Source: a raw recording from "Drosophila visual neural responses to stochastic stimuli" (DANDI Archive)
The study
The authors image neurons of the motion-detection circuit in the optic lobe of living fruit flies during visual stimulation. They alter ion channel expression in single cell types to ask how the timing of excitatory and inhibitory inputs relates to the speed tuning of motion detection.

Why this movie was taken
It is one of many recordings of cell-type responses, here from a female control fly with no manipulation listed. Axons of Mi1 neurons, excitatory medulla inputs to the direction-selective T4 cells, express GCaMP6f (brighter when calcium rises). Two-photon imaging, 930 nm excitation; one greyscale fluorescence panel. The clip is an excerpt of about 60 s (195 frames, each averaging 4 raw frames, about 0.31 s apart), assuming the stated 13 Hz; a series header says 3 Hz. The stimulus shown is not stored and the scale is not recorded. Most raw frames were shifted back after the archive's motion correction, so black margins and jumps can be processing effects. Horizontal stripes or uniform flicker are probably stray stimulus light. Smoothing is 1 px, contrast is fixed, bleaching is uncorrected, and the view may be rotated or mirrored. The clip was not chosen for its content.

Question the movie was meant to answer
Does calcium signal in control Mi1 axons change over time during a visual-stimulus session, and if so where and how?

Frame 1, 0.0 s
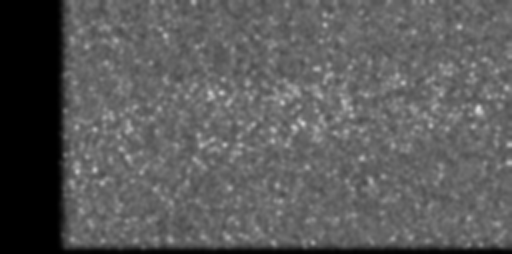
Mi1 neurons carry the brightness-increase (ON) signal through the fly's medulla, and at this moment their axons show only weak GCaMP6f fluorescence, as expected when calcium is near rest. From other work, each medulla column holds one Mi1 cell, whose largest lamina input is L1. L1 releases glutamate in the dark and less in light, and glutamate-gated chloride channels help turn that into an ON response. Mi1 keeps its ON response when the glutamate channel GluClα is removed from Mi1 alone, and GABA receptors also contribute, so the sign inversion is shared by several synapses (PMC6845231). Once Mi1 depolarises, calcium enters its terminals and acetylcholine excites T4 dendrites in layer M10. T4 compares this input with differently timed inputs to detect motion direction, so the duration of Mi1's response may help set which speeds T4 prefers. This control fly supplies the unmanipulated timing against which altered channel expression can be judged.

Here the signal is slightly enriched in a broad, patchy band crossing the tissue, about a tenth above the surrounding neuropil, probably a medulla layer where the terminals of many Mi1 columns lie side by side. Individual terminals cannot be resolved, because most bright specks are as small as photon noise. One frame cannot tell resting indicator from a weak response, and the stimulus is unknown. A calcium response should brighten the band, or column-sized patches within it, and persist over several frames.

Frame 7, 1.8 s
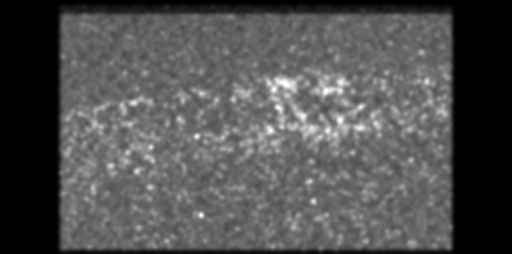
Calcium has probably risen in Mi1 terminals along the whole layer within the last 0.3 s, most strongly in mid-layer. For the first 1.5 s the axons stayed dim, with no change beyond flicker. Now both arbor rows stand about three times as far above the surrounding neuropil as before. Mid-layer columns gain most, in several large clumps, but the columns at both ends at least double too. The neuropil beyond the rows on one side did not brighten at all, which argues against stray stimulus light. If this is a response, light increasing over a wide part of the visual field probably depolarised many Mi1 cells at once and opened their calcium channels.

The layer now resolves into two bright rows flanking a dimmer core, perhaps two levels of terminal arbor or the borders of one arbor layer. This coincides with an abrupt change in the frame-alignment shift, so better-aligned averaging, or a slightly different focal plane, could have uncovered terminals that were already bright. Only a rise and decay at stable alignment would confirm a calcium response.

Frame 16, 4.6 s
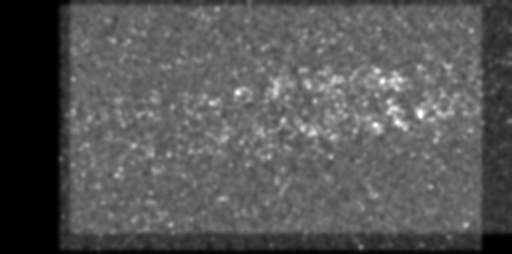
Mi1 terminals have just held a strong, layer-wide calcium rise for about 2.5 s and are now losing it. From 2.5 to 4.3 s both arbor rows stand about five times as far above the neuropil as they did before 1.8 s, with only a partial dip at 3.1 s. The gain survives several small changes of alignment, so sustained ON input keeping calcium channels open explains it better than one lucky view through the arbors. The dimmer core between the rows brightens with them, and thin processes below the layer, probably Mi1 axon shafts or fine neurites, show best while the terminals are bright. They may share the raised calcium or lie in the same focal plane.

The columns do not all follow the same course. Between 3.7 and 4.3 s, with alignment nearly unchanged, columns toward one end brighten in both rows while mid-layer clumps fade. A stimulus reaching neighbouring points of the visual field in turn could cause this, though a slight tilt of the focal plane could too.

By 4.6 s the signal has more than halved. That fast a fall is within reach of GCaMP6f, but it comes with a large alignment jump that smears or defocuses terminals, so its cause is uncertain.

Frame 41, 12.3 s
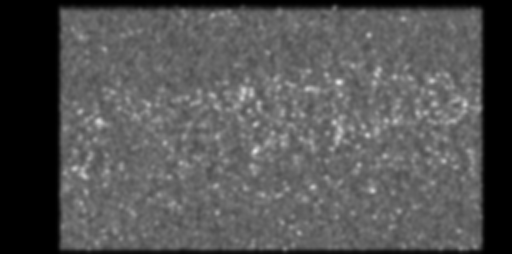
Mi1 terminals lose the rest of their rise, brighten once more for a moment, and then stay near rest for several seconds, as expected if ON drive ended and calcium was cleared. After 4.6 s both rows keep about a third of their peak signal, and by 5.8 s they are nearly at the starting level. At 6.5 s they brighten again to about half the earlier peak, mostly in the columns toward the end that was last to fade, and by 7.1 s this too has gone. Each step takes less than a second, which GCaMP6f can follow, so no slow decline in input is needed. Alignment shifts at most of these steps, and the brief loss at 5.8 s could be a passage out of focus.

From 7.1 to 12.0 s the rows barely rise above the background through many different alignments, so this weak state does not depend on one position of the tissue. The terminals at the opposite end then become the clearest, most of all at 9.5 s, in a modest gain that barely reaches the other columns. By 12.3 s finer clumps reappear along the layer, still far below the rise at 2.5–4.3 s.

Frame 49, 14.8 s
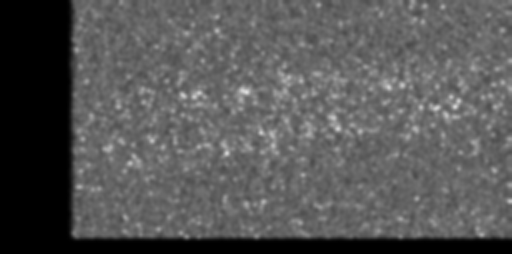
Mi1 terminals flare again, most strongly in mid-layer, in a brief event that is probably a calcium transient but possibly a passage through focus. The arbors are faint until 13.5 s. At 13.8 s both rows brighten almost threefold within about 0.3 s, to roughly two-thirds of the peak at 2.5 s. Columns all along the layer gain, while the neuropil beyond the rows barely changes, which argues against stray light. The flare is still strong at 14.2 s and most of it has gone by 14.5 s, with only weak clumps now. That time course suits GCaMP6f, and an ON input reaching many columns would raise calcium in both rows.

The frame at 12.3 s had practically the same alignment and unsmeared edges, yet its terminals were less than half as bright, so sideways displacement and averaging cannot explain the flare. Depth still could. Thin processes below the layer, probably axon shafts, sharpen at 13.8 s together with the terminals, as in the rise around 2.8 s. They may share the raised calcium, or that plane may cut through both. The flare also shows that the earlier fade was not permanent bleaching.

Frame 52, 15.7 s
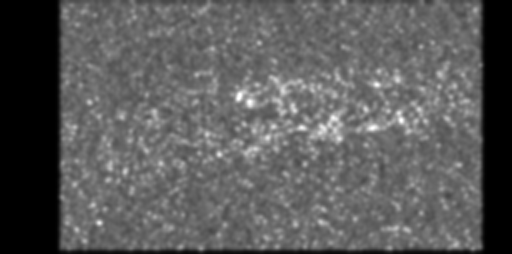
Mi1 terminals over roughly half of the layer brighten again, about 1.9 s after the flare at 13.8 s, so their columns may be receiving a second ON input. The arbors stay weak through 15.4 s. By 15.7 s, clumps flare in both rows from mid-layer toward one end, most continuously in one row and as a compact bright spot in the other. Terminals toward the opposite end remain dim, and the surrounding neuropil changes little. A rise within about 0.3 s is fast enough for GCaMP6f, and activation of a contiguous set of columns would suit light increasing over part of the visual field.

Mixed alignments blur the terminals at 15.1 and 15.4 s, which exaggerates the jump. Yet the arbors were also weak at 14.8 s, when the averaging looked clean, so blur alone does not explain the gain. A tilted shift in focus still could. Two flares do not establish a stimulus rhythm, and the decay of this one is not yet visible.

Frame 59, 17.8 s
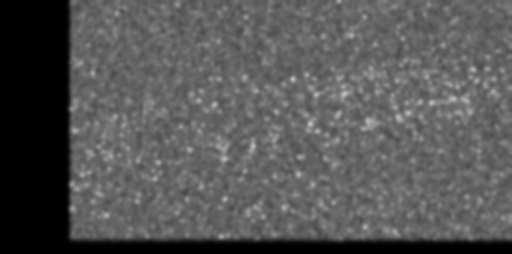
Mi1 terminals now give the best candidate calcium response so far: it jumps up by 16.0 s, holds until at least 16.6 s and has largely collapsed by 17.2 s. Both arbor rows brighten, and the gain reaches the end of the layer that was dim at 15.7 s, so more columns are involved than that note suggested. At 16.6 s the rows reach about six times the resting excess over the neuropil, above the 13.8 s flare and slightly above the peak at 2.5 s. Mid-layer columns and those toward one end stay brightest across three frames with small alignment changes, while the surrounding neuropil barely brightens. This favours calcium entry sustained by ON input, probably strongest in those columns, over stray light or blur. When input stops, channels close and calcium is cleared, and the fall is fast enough for GCaMP6f.

The alignment at 16.6 s is practically that of 12.3 s, when the rows had only a quarter of this signal, so sideways displacement does not set the brightness. Focus still confounds the amplitude. A thin process, probably an axon shaft, appears below the layer at 16.6 s, and alignment shifts during the decline. However, the terminals remain dim at 17.8 s despite clean edges, so mixed averaging alone cannot explain the loss.

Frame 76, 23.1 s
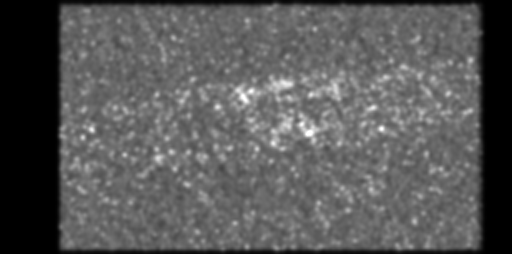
Mi1 terminals leave a weak state of about 4 s in a sudden layer-wide rise, probably because ON input to many columns opened their calcium channels. Apart from a small gain at 19.7 s, spread fairly evenly along the layer, both arbor rows stay faint until 21.8 s. At 22.2 s they stand nearly three times as far above the neuropil, along the whole layer. The alignment at 21.2 s was nearly the same, and the rows were faint then, so shifted averaging does not explain the gain. The rise is less than half as strong as that at 16.6 s.

The signal dips at 22.8 s, when the averaging is mixed, and recovers by 23.1 s. At that point compact mid-layer clumps shine in both rows and the columns at the end opposite the usual bright one are weaker, while those toward the bright end change little. Mid-layer cells may be receiving stronger input, but a slight tilt of the focal plane would give the same pattern. The spacing of the rises still shows no clear stimulus rhythm.

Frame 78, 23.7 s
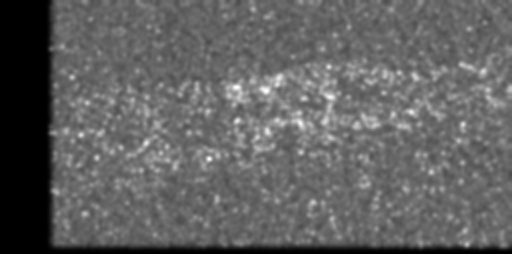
Mi1 terminals keep up the signal that began at 22.2 s, so ON drive to many columns probably continues. Both rows together change little between 23.1 and 23.7 s. What changes is the distribution: the columns at the end opposite the usual bright one, weak at 23.1 s, nearly double by 23.7 s, while mid-layer clumps stay brightest. Fresh calcium entry could do that, but a dip and return confined to one end, with large alignment jumps, fits a tilt of the tissue through the focal plane better. This weakens the suggestion that mid-layer cells received stronger input at 23.1 s.

The terminals form broad, grainy rows at 23.4 s, then two narrower rows around a dim core at 23.7 s. A short process seems to bridge the rows mid-layer, where signal between the rows was also high in the rises around 2.8 and 16 s. If it is an axon shaft, it supports the idea that one Mi1 cell arborises at both levels, where a single depolarisation could raise calcium together. The link is tentative, because single processes here are little above the speckle.

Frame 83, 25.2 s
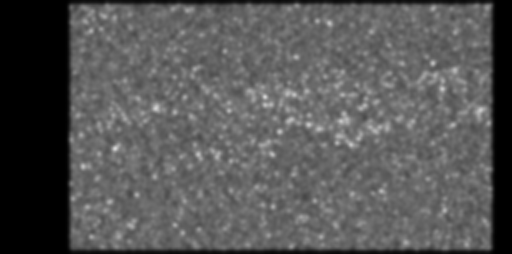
Mi1 terminals lose the signal they have carried, with interruptions, since 22.2 s, probably as ON drive waned, calcium channels closed and calcium was cleared. The mid-layer columns stay bright at 24.0 s while the end columns are already weaker; mid-layer clumps persist less strongly at 24.3 s, and by 24.6 s both arbor rows are nearly lost in the background. A fall over roughly 0.6–0.9 s suits GCaMP6f. Mixed alignments blur the terminals at 24.3 and 24.6 s, but they remain dim at 24.9 s with clean edges, so blur alone does not explain the loss. Movement out of focus still could, because the tissue is displaced differently in these frames than at 23.7 s.

At 25.2 s, modest clumps appear in one row beside the mid-layer group, and short stretches at the layer's end sharpen. The average signal has barely risen and the change comes with a large alignment jump, so a different plane is likelier than new calcium entry.

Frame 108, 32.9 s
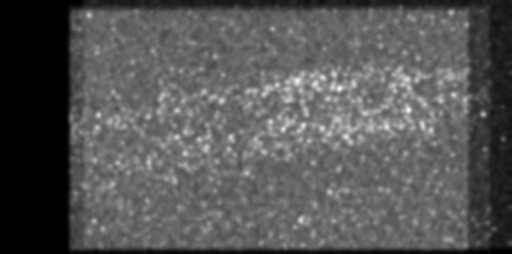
Mi1 terminals brighten twice here with about 5 s of weak signal in between, probably two periods of ON drive separated by one without it. At 25.5 s both arbor rows more than double within 0.3 s. Alignment and edges are practically the same as at 25.2 s, so neither sideways displacement nor averaging explains this rise. It holds until 26.2 s, fades through 26.8 s and has gone by 27.1 s. The rows then stay weak through 31.7 s, except for modest clumps in both rows at the opposite end from about 29.5 to 31.4 s.

The second rise starts at 32.0 s in mid-layer, at an alignment close to that of the weak frames just before it. It peaks at 32.3–32.6 s, most from mid-layer toward one end, and about a third of it has been lost by 32.9 s. The neuropil beyond the rows barely changes, so many adjacent columns probably depolarised together and opened their calcium channels.

The start at 32.0 s comes about 10 s after the one at 22.2 s, which could be a stimulus period, though two intervals alone cannot show it. Depth remains a confound for the amplitude.

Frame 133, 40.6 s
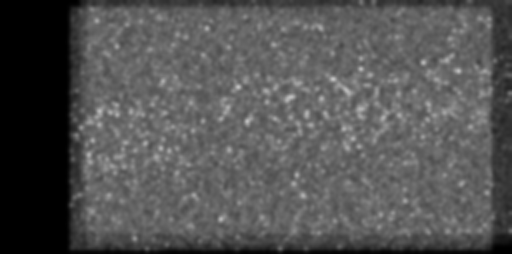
Mi1 terminals hold the rise that began at 32.0 s for about 2.5 s, lose it, recover part of it once, and then return to rest, probably as ON drive waned, calcium channels closed and calcium was cleared. From 33.5 to 34.5 s both arbor rows remain bright from mid-layer toward one end, despite a large alignment change and unblurred edges, so the gain was not an averaging effect. The rows halve at 34.8 s and are near the resting level at 35.1 s, within the speed of GCaMP6f and with almost no change of alignment. A smaller rise at 36.3–36.6 s occupies much the same half of the layer, perhaps from renewed input or a return to focus, and is lost by 37.2 s. The rows then stay weak to 40.6 s.

The active stretch, from 32.0 to about 37 s, lasts about as long as that from 22.2 to about 27 s, and a weak stretch of about 5 s separated them. Alignment at 38.2 and 40.6 s is broadly similar to 32.9 s, yet the rows are far dimmer, so sideways displacement cannot explain the loss. Depth could still alter the amplitude: in the weak state the opposite end is relatively clearer, as at 8.6 and 30.5 s. That may simply be the resting pattern left when the responding columns fall silent.

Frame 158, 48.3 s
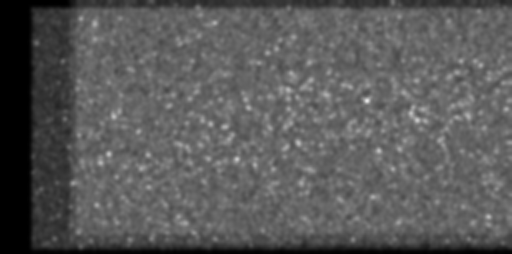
Mi1 terminals go from near rest to another layer-wide rise lasting about 5 s, probably because renewed ON input opened calcium channels in many columns, and lose it when drive ends. Both arbor rows are faint through 41.8 s, begin to brighten at 42.2 s and are bright along most of the layer by 42.8–43.1 s, strongest toward one end. They stay raised at 44.3 s, dip at 44.9 s, recover at 45.5–45.8 s with the signal now concentrated mid-layer, and are still bright at 46.8 s. By 47.1 s about half the signal has gone, and by 47.4 s the rows are at rest, where they remain.

This makes the rhythm persuasive. Rises start at 22.2, 32.0 and 42.2 s, each followed by about 5 s of raised, uneven signal and about 5 s near rest. The earlier bright periods, 1.8–6.5 s and 13.8–17.2 s, fall in the same half of a 10 s cycle. The sideways displacement of the tissue does not follow this cycle, and frames with matching alignment still differ about twofold between its two halves. A stimulus alternating about every 5 s is therefore the likeliest cause. Full-field flashes of 5 s are used to drive Mi1 in other work, where calcium rises at light ON and then settles to a plateau (PMC6845231). Movement in depth probably adds the dips within each bright period.

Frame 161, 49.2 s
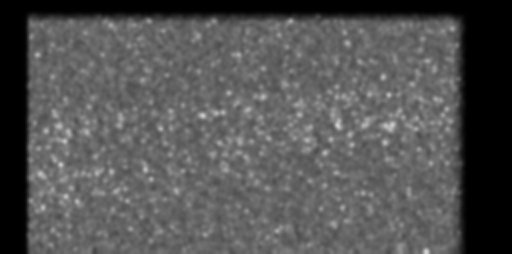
Mi1 terminals stay near rest, with no sign of a new calcium response. The rows have held the same weak level since 47.4 s, and the small clumps that gather at one end of the layer by 48.9 s, and remain at 49.2 s, are little above the speckle and far below the layer-wide rise at 42.8–43.1 s. Weak ON input to a few columns could do this, but resting indicator would look the same. The pause comes where the earlier cycles also had their weak half, so low calcium is the simplest reading.

The whole layer also steps sideways in the view at about 48.3–48.6 s and stays displaced, bringing a new part of it into the frame at one end. Clumps that look new there may be terminals that were simply outside the view before, so they cannot be compared with earlier frames.

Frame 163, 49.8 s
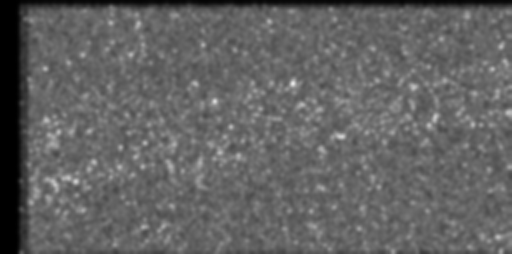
Mi1 terminals remain near rest, so there is still no sign that ON input has reopened calcium channels across the layer. The clumps at the end of the layer described at 49.2 s persist, blurred at 49.5 s by mixed alignments and clear again now. They occupy both arbor levels at nearly the same tissue position despite the alignment jump, so they are probably real terminals rather than speckle. Without a clear rise and decay, they could be resting indicator or weak calcium in a few columns.

The compact clump toward the other end does not persist. Thin curved outlines appear near there and beside the lower row, but they are no stronger than chance alignments of speckle, so they say little about focus. The weak state has now lasted since 47.4 s, much like the pauses at 27.1–31.7 and 37.2–41.8 s, and it spans several displacements of the tissue. That makes a real pause in Mi1 calcium likelier than a loss of focus.

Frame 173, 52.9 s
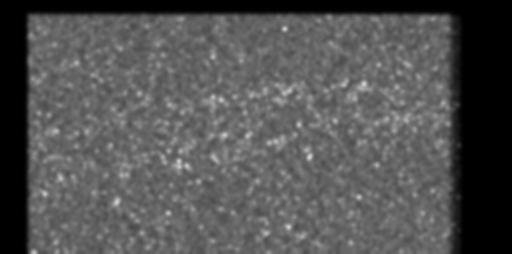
Mi1 terminals go from their weak state to a brief layer-wide rise, probably as ON input depolarised many columns and opened their calcium channels. Both arbor rows stay faint through 51.7 s. At 52.0 s clumps brighten in both, most in mid-layer, and by 52.3 s the gain runs along most of the layer while the surrounding neuropil barely changes. Mixed averaging at 52.3 s should blur terminals, not enhance them. Most of the gain is gone by 52.9 s, fast enough for channel closure and calcium clearance reported by GCaMP6f.

Both rows remain traceable around a dim core at 52.9 s, so the arbors have not wholly left focus and falling calcium could explain the loss, although the large new displacement leaves a partial depth change possible.

This rise starts about 10 s after that at 42.2 s, just as those at 32.0 and 42.2 s followed their predecessors. That supports a repeating stimulus as the source of Mi1's drive.

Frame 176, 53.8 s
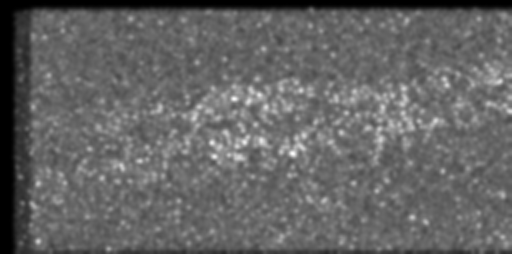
Mi1 terminals brighten again within about 0.3 s, and by 53.8 s the signal runs along most of the layer, so many columns either receive renewed ON input or return to focus. At 53.2 s clumps gain in both arbor rows, most strongly in mid-layer, although alignment is close to that at 52.9 s. Sideways displacement therefore does not explain this first gain. The rows look weaker at 53.5 s, when averaging is mixed, then strong at 53.8 s, while the surrounding neuropil changes little. Part of the layer's end has only now entered view, so its apparent gain cannot be judged.

This quick return weakens the 52.9 s reading of calcium clearance. The earlier bright periods lasted about 5 s with dips inside them, so ON drive probably continues here, and a dip lasting under a second fits a brief movement out of focus at least as well.

Short processes, probably axon shafts, extend from the lower row beside bright terminals, as fine processes did in the strong rises at 2.8, 13.8 and 16.6 s. Shafts and terminals could share raised calcium, or this plane may simply cut through both.

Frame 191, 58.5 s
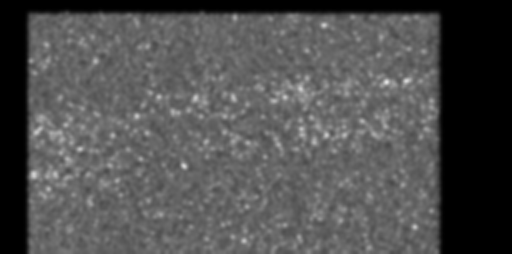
Mi1 terminals reach the peak of this bright period at 54.2 s and then fall back to rest in steps, as expected if ON drive ended while brain movement shifted which arbors were in focus. At 54.2 s both rows stand highest, along nearly the whole layer and more strongly than at any time since 32.6 s, even though mixed averaging should blur them. They remain fairly bright at 54.5–54.8 s and are weak by 55.4 s. By 56.0 s clumps brighten along much of both rows again, then are largely lost by 56.9 s. Both the rises and the falls are fast enough for GCaMP6f. From 57 s the rows stay weak, with only a slight gain at 57.5 s, and the patchy clumps now are no brighter than rest.

At 57.8 s a thin process ending in a bright spot, perhaps an axon varicosity, stands out beside dim arbors in a single frame, so it may be a brief passage through focus.

The uneven signal from 52.0 to about 56.5 s fills the same half of the 10 s cycle as the earlier bright periods, and the weak state after it fills the other half. Mi1 signal therefore most likely follows a repeating stimulus. Without the stimulus record or a depth reference, the smaller dips within each period cannot be assigned to calcium or to movement.

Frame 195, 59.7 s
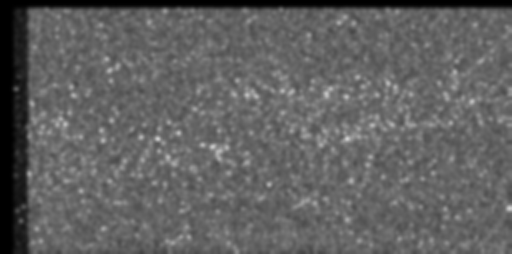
Mi1 terminals end the clip near rest, and nothing here amounts to a new calcium response. The clumps of 58.5 s lose contrast by 58.8 s and stay indistinct at 59.1 s, and the rows' average signal never leaves the resting range. By 59.7 s both arbor rows can be traced around a dim core, still far below the 54.2 s peak. The weak state has lasted about 3 s, in the part of the 10 s cycle where the earlier pauses also fell, so low calcium without ON drive is the simplest explanation.

The tissue is displaced far sideways at 59.7 s, bringing more of the layer's end into view, so terminals there cannot be compared with earlier frames. A thin oblique process near that end, probably an axon shaft, may likewise be newly exposed rather than newly active. The two rows persist as arbor structure at rest, as expected from resting indicator in the terminals.

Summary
From other work, each medulla column holds one Mi1 neuron. Less glutamate from L1 in light, together with GABAergic inhibition elsewhere in the circuit, gives Mi1 its ON response (PMC6845231). Calcium then enters its terminals, and acetylcholine excites T4, which uses the timing of this and other inputs to detect motion direction. GCaMP6f reports the calcium step, not release or T4 output.

Mi1 terminals started weak (0.0 s) and resolved into two patchy arbor rows around a dimmer core. Signal then alternated between raised and resting states in a cycle of about 10 s. Bright periods fell at 1.8–6.5, 13.8–17.2, 22.2–26.8, 32.0–36.9, 42.2–47.1 and 52.0–56.3 s, separated by pauses near rest. The strongest moments were at 2.5 and 16.6 s, when the rows stood five to six times as far above the neuropil as at rest; later peaks were about half to two-thirds of that. The resting level did not fall, so bleaching was slight. Within each bright period the signal dipped or broke up, often with movement of the tissue. The terminals ended weak (59.7 s).

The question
Largely answered. Calcium signal in control Mi1 axons very probably does change, in both arbor rows and along most of the layer, while the neuropil on one side of the layer does not change. Almost every bright frame (51 of 52 with more than about twice the resting signal) falls in the same half of a 10 s cycle. Sideways displacement does not follow that cycle, and frames with matching displacement are more than twice as bright in its active half (about 2.4 against 1.0 in the same units). The rise from 25.2 to 25.5 s happens at unchanged alignment, and 12.3 and 16.6 s share an alignment but differ fourfold. A second recording of this fly and two of three other control flies examined also show a period near 10 s. A stimulus alternating about every 5 s is the likeliest cause, but no stimulus record confirms it. Depth movement is unmeasured, so amplitude, exact duration and the dips inside each bright period remain uncertain.

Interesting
The two rows brighten together almost frame by frame throughout (for example 2.5, 16.6 and 43.1 s). They could be two arbor levels of the same Mi1 cells sharing one depolarisation, as Mi1 has arbors at M1, M5 and M9/10, or two edges of one arbor layer. Confidence is high that they vary together, low on which layers they are. Sparse single-cell labelling with a layer marker, imaged at both levels, would decide.

Gains favour mid-layer toward one end (3.4, 16.6, 32.6 s), whereas at rest (8.6, 30.5 s) that advantage nearly disappears and the opposite end can look clearest. Those columns could view the better-stimulated part of the visual field, express more indicator or lie better in focus. Confidence is low. Mapping receptive fields while recording a calcium-insensitive red marker would test this.

Thin processes below the layer, probably axon shafts or fine neurites, show best when terminals are brightest (2.8, 13.8, 16.6 s); those glimpsed when terminals are dim are mostly no stronger than speckle. Shafts may share the calcium rise, or the same plane may cut through both. Confidence is moderate that they brighten together, low on why. Fast volumetric imaging with the red marker would separate the two.

